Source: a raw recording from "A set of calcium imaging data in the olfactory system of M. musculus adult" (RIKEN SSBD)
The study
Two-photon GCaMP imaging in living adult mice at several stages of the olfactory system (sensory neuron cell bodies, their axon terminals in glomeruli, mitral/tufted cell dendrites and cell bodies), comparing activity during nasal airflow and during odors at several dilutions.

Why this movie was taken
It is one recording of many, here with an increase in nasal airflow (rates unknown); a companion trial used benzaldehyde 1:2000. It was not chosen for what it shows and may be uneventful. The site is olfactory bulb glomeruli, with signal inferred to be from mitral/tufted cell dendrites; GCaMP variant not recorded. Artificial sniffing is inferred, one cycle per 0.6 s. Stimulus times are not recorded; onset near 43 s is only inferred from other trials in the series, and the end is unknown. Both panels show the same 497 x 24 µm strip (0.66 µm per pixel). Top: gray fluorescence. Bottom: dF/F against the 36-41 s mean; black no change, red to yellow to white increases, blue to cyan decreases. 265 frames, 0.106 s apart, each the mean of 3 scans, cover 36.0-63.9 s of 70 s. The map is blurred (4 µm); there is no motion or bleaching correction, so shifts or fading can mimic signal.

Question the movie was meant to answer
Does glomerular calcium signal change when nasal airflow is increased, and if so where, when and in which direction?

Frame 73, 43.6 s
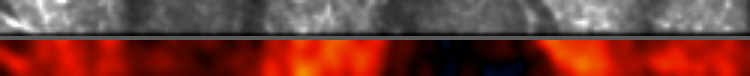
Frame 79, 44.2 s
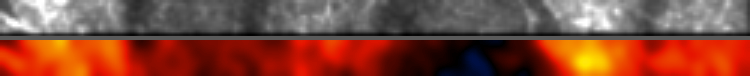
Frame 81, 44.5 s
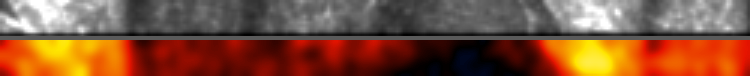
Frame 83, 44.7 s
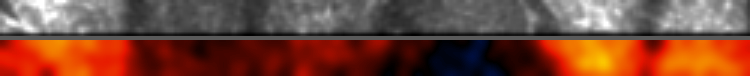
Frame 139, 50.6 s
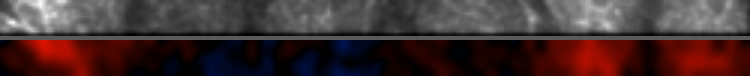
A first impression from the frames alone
Sustained response in slow, irregular waves that ignore the 0.6 s sniff beat. The frames and kymograph show this glomerulus raised for about 13 s, in uneven waves about a second apart with surges near 44.7, 47.3, 51.0 and 56.0-56.5 s. The end and fifth glomeruli pulse every 0.60 s in the same recording, so sampling and indicator speed do not prevent a beat from being seen. Established: mitral and external tufted cells can produce long-lasting depolarizations and bursts outlasting a single input. Inference: airflow may release a network-generated rhythm in these tufts, with inhalations giving only a permissive drive. Summation of asynchronous, slowly adapting sensory input is the main alternative.

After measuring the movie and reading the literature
Slow uneven waves hide a weak sniff beat
One of six odor-processing units in a mouse's brain rose in slow, uneven waves when airflow through the nose increased and showed no sniff beat as a whole, but a closer look found a weak 0.6 s beat in its central part, so it does not truly ignore the ventilation.

The claim that this glomerulus ignores the 0.6 s sniff beat does not survive a closer look. Averaged as a whole during increased airflow, it has no detectable beat: a 0.601 s sinusoid explains 1.8% of its fast variation, against 68-78% in three neighbours and 22-25% in two weak ones, so it is 1 of 6. But its centre compared with its right edge carries a 0.6 s beat in 6 of 6 epochs over two movies; here it is 0.029 dF/F, above a limit of 0.012, in both halves of the epoch. Whole-glomerulus averaging hid it: the phase differs across columns, and slow waves set a detection limit where 0.03 is caught at about 70% of phases and only 0.04 always. In the companion odor trial a whole-glomerulus beat appears too.

What stands is the rest of the observation. The glomerulus rises at 43.5 s, stays up about 13 s, and wavers in 12 peaks spaced 1.08 s on average, SD 0.46 s. Left and right parts move together (r about 0.9), neighbours do not share the waves, and in-plane motion or clipping does not cause them. The three-scan average removes only 5% of a 0.6 s beat, and the excerpt covers the whole response. Movement in depth cannot be measured and might add to the small beat.

The proposed cause, airflow releasing a network rhythm, is not supported. Similar slow fluctuations precede airflow; it enlarges them about 1.7-fold, but odor barely does. The 1 Hz peak is marginal against correlated noise (p 0.052), so 'waves' means irregular fluctuation, not rhythm. Different timing in the companion (r -0.20) fits internal variability, but that is a different stimulus. The tests that matter, repeated airflow trials with sensory terminals and airflow pressure recorded, cannot be run here.

I conclude that one glomerulus has a weak, uneven beat under larger irregular fluctuations; where the fluctuations arise is untested, and nothing is claimed for other glomeruli or animals. The nearest known result that I opened, PMC8059884, shows strongly and weakly respiration-coupled glomeruli side by side in awake mice, with coupling depending on odorant. What is left as new is only that second-scale waves masked a beat in one airflow trial. The likely source paper (Iwata et al. 2017) could not be opened and may plot this recording.

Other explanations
1. Airflow releases a network rhythm with inhalation only permissive (first reader). Needed tests: absent before airflow (came out against: waves present); a firm spectral peak (against: p 0.052); no beat (against: beat in centre); sensory terminals of the same glomerulus (cannot be run); repeat airflow trials (cannot be run). For: glomerulus-wide synchrony, about 1.7-fold growth with airflow, different timing in the companion, two surges at 56.0 and 56.5 s as neighbours decline. About 0.05.
2. Truly unlocked, near-tonic drive. For: whole-ROI result. Against: central beat, and whole-ROI beat in the companion. About 0.1.
3. Irregular sensory input copied by the tufts. Fully asynchronous input should average to a smooth trace, so a shared slow component is needed. It concerns the origin of the waves and fits the best explanation; not separable without terminals.
4. Arousal, breathing or centrifugal input. Against: G6-G5 r 0.04, G6-G1 -0.19, G6-G4 -0.09; G5, G1 and a gap together explain 2% of G6. About 0.05.
5. Artefact as the source of the waves. In-plane motion, noise and clipping excluded; depth movement in one glomerulus unlikely. About 0.03.
Companion only: its odor-time beat in G6 has the phase of bright G5. It does not fade with distance from G5 (raw amplitude 0.007-0.0105 from x 656 to 740), which speaks against simple nearby scatter, though diffuse light remains possible.

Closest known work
Nearest: PMC8059884 (opened, passages). Glutamate onto mitral/tufted dendrites in awake mice: many glomerulus-odorant pairs not modulated by respiration, and one glomerulus coupled for one odorant and not another. Same: strongly and weakly coupled glomeruli side by side, coupling depending on stimulus. Different: glutamate, odor, awake; here calcium, airflow, inferred artificial sniffing. Left as new: second-scale waves masking a beat that survives in part of one glomerulus, one airflow trial.
PMC7378796 (opened, passages): 90.2% of anesthetized and 64.6% of awake sensory glomeruli significantly sniff-locked by one measure. Different: inputs, no slow waves in passages read.
PMC3432043 (opened, in part): rat mitral/tufted cells include a non-synchronized class. Different: single cells.
PMC13116878 (opened, passages): ongoing calcium fluctuations in active glomeruli of awake mice. Different: no beat test.
PMC6597857 (opened, passages): excitation outlasting one inhalation, possibly intrinsic. Different: odor, inhalation-linked.
PMC3610170 (abstract only): irregular awake dynamics predicted by sniff timing.

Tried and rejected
- My first version said G6 had no detectable beat; sub-region tests overturned that.
- Waves as multiples of 0.6 s: peak phase p 0.47, rise phase p 0.26; only 10-12 events, weak power.
- 1.2 s subharmonic: 2.3% in airflow; 32% at baseline, but another frequency reached 49%: broad slow power.
- A true ~1 s oscillation: not established.
- Small-block test in G6 during airflow: not significant (15% of frequencies as large), a result against the central beat; slow waves dominate every block. Top-minus-bottom of the centre was also not significant in airflow.
- Travelling wave: best left-right lag zero at 0.106 s sampling.
- Motion, clipping, duplicates: checks. Apparent sideways shift does carry the beat (0.045 pixel) but is too small. Companion local shifts were unstable and not used.
- Averaging: 3-scan mean keeps 95% of a 1.66 Hz beat. A pulse near 8.5 Hz could alias to about 1 Hz at 11% gain; it should be regular, unlike these waves.
- Slow-band baselines in a check, and companion G2/G5 baselines in a check, suffer filter edge effects at onset.

